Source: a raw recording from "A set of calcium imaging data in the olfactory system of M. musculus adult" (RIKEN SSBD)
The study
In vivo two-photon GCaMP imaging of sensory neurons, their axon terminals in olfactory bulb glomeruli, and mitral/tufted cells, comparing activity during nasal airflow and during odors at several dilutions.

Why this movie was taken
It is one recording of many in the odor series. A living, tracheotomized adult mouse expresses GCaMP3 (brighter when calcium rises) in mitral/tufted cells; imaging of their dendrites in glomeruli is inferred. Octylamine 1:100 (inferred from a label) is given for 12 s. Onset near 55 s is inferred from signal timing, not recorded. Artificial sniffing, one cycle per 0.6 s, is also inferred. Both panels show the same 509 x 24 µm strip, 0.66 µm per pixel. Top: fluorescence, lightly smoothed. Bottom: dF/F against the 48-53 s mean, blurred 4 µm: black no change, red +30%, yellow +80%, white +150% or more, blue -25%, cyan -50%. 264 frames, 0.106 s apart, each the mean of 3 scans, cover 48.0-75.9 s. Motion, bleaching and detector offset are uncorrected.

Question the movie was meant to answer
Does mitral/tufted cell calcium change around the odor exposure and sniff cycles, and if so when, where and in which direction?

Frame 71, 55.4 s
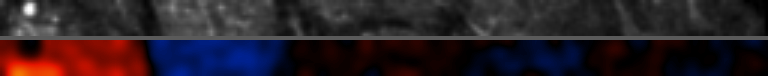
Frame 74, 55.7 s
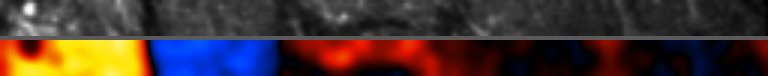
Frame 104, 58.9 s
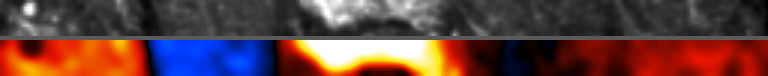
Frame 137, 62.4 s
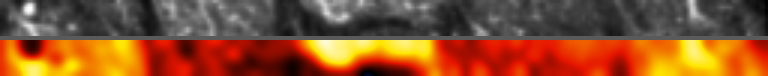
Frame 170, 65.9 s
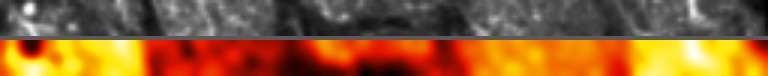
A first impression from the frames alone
One airflow-driven glomerulus is silenced, excited above baseline during the odor, then suppressed again after the inferred odor end. Seen: GCaMP3 misses a sniff peak at 55.4-55.7 s, bottoms near -27% with its rhythm gone, climbs to about +15 to +22% while the inferred odor continues, then drops to about -12% from 67.2 s with only a weak, later-phased rhythm. The sign therefore changes twice during one presumably constant stimulus. Steady lateral inhibition from neighbours fits poorly, because the spot territory stays high throughout and the strongest neighbour falls together with it at 67.2 s. Inference: octylamine may suppress ongoing airflow-driven receptor activity or recruit presynaptic inhibition, followed by adaptation of that inhibition; the second suppression would be the after-effect. Odors can inhibit sensory neurons as well as excite them, so the sign need not be set in the bulb.

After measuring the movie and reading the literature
Odor silences, then excites, an airflow-driven glomerulus
In one glomerulus of a mouse olfactory bulb, the pulsing caused by each artificial sniff stops when octylamine arrives, activity then climbs above its resting level after about six seconds, and it falls again around the apparent end of the odor, in all four repeat trials examined.

What could not be tested: there is no blank odor, no imaging of sensory terminals, no drug and no stimulus trace. The mechanism is open, and everything below concerns one glomerulus in one field, apparently one animal, over four repeat trials.

Before odor this glomerulus is the brightest in the strip and pulses with each artificial sniff. When octylamine arrives it misses its next pulse and loses at least nine tenths of its rhythm in 4 of 4 trials, with dF/F near -28% in the main movie. It recovers from about 58 s, crosses baseline near 61 s and averages +12% to +21% at 63-65 s in 4 of 4. It falls below baseline after about 67.2 s, twelve seconds after onset, in 4 of 4.

Projection or averaging is unlikely to have produced this. Each frame averages three scans, which blurs timing by about 0.1 s, far less than these changes. The display may clip black, so sizes are uncertain but signs are not. All three signs survive subtraction of the neighbouring dark border. The change covers the glomerulus with little shift, and a static spot is stable. The excerpt ends at 75.9 s, so full recovery is not seen.

Several measurements cut against the first reading. The second reversal falls at the inferred odor end, so only one sign turn is established during odor. The rise sags before then; in trial 11 it is gone by 66-67 s after border subtraction. In the main movie the lasting post-odor deficit is only 3-5%. Neighbour D shows a milder dip, ramp and drop without being silenced.

The strongest responder C mirrors the recovery (correlation -0.92 to -0.97) but is too late to start the suppression: 93-98% of the fall precedes C's half maximum. Territory A rises together with the fall, so inhibition from A or unseen glomeruli, or direct inhibition of airflow-driven sensory neurons, all remain. I favour fast loss of drive over a slower excitation. That is inference, helped by PMC8578712, the nearest paper opened: suppression survives GABA-B block, while glutamate-receptor block removes it and leaves a slow increase. This weakens presynaptic GABA-B inhibition as the cause.

After odor the weak rhythm lags D by more than 40 degrees in 39 of 40 cycles, against 0 of 44 before. Scattered light does not explain it; residual octylamine may, since the phase approaches that of odor-excited E. What is new is the order of events in one airflow-driven glomerulus and this lag. The likely source paper (Iwata et al. 2017) could not be opened and may plot it. A repeatable new case of a known kind.

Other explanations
1. Lateral inhibition from the strongest responder C. For: B mirrors C's decay during odor (correlation -0.92 to -0.97, 4/4), which the first reader underrated; C could shape the recovery. Against: B completes 93-98% of its fall before C reaches half maximum in 4/4; after odor B and C correlate positively (0.12-0.85). About 7% as sole cause.

2. Lateral inhibition from A or unseen glomeruli, with fatigue. For: simultaneous onset. Against: A stays high, B-A correlation during odor is positive (0.46-0.74), so waning must be added. About 30%, overlapping the main explanation.

3. Presynaptic GABA-B inhibition with adaptation (part of the first reader's idea). Against: mitral/tufted suppression persisted under GABA-B block in PMC8578712. Untested here. About 10%.

4. Receptor-level inhibition of sensory neurons plus slower activation or adaptation. For: onset within about one sniff, loss of airflow rhythm; odor inhibition of sensory neurons is known. Against: terminals not imaged. About 35%, within the main explanation.

5. Airflow change at valve switching. Against: rhythm stays 1.665 Hz and D keeps its phase within about 30 deg. Not excludable without a blank. About 5%.

6. Motion, focus, bleaching, scattered light. Against: checks in checks. Under 3%.

7. For the late phase only: residual octylamine still driving B. For: B's post-odor phase comes within 19-39 deg of the odor-excited glomerulus E, and E and A remain raised. This is the leading ordinary explanation for the lag.

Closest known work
Nearest: PMC8578712 (opened, passages). Same: two-photon mitral/tufted GCaMP with artificial inhalation, suppression of ongoing glomerular output, and a slow increase when suppression is blocked. Differs: there the increase appears under APV+NBQX; here it appears by itself within the odor.

PMC8059884 (opened, passages): facilitating, adapting, suppressive (7.2%) and biphasic (3.5%) glutamate signals. Differs: shorter odors; this order and an airflow-phase comparison not seen in passages read.

PMC7335155 (opened, passages): sensory-neuron antagonism; inhibitory responses more easily detected in glomeruli than somata. Differs: sensory input, no such sequence read.

PMC11908152 (opened, passages): suppressed-to-excited with concentration, not time.

PMC6397952 (opened, passages): cells signalling concentration increments or decrements; no such sequence read.

PMC7073388 (opened, passages): respiration-locked GCaMP3 fluctuations in amine-receptor glomeruli; no such sequence read.

PMC3610170 (opened, passages): mitral/tufted glomerular dynamics under anesthesia relatively simple; no such sequence read.

PMC13116878 (abstract only): airflow-linked basal glomerular activity. Inagaki 2020 Cell Rep: citation only.

Left as new: the order silencing, spontaneous excitation, fall in one airflow-driven glomerulus, and the later airflow phase afterwards.

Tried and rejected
Motion or focus. Bleaching. Diffuse background as cause of the late rise: subtracting the dark border keeps it positive at 63-65 s in 4/4, though about a quarter to two fifths smaller. Scatter as cause of the late phase: border almost silent after odor; A and C ruled out by the silent window in the main movie. In the other three trials B's residual rhythm in that window is larger (raw 0.0025-0.0035), so there that particular test is weaker. Partial-glomerulus effect. C as cause of onset. Waveform distortion as cause of the phase: peak and trough both shift, but 8 bins at 0.106 s sampling cannot exclude some shape change. First decoding scripts failed (a check in part) and were rerun. Searches 14, 15, 23-25 and 29 showed no identical sequence in titles and abstracts returned.

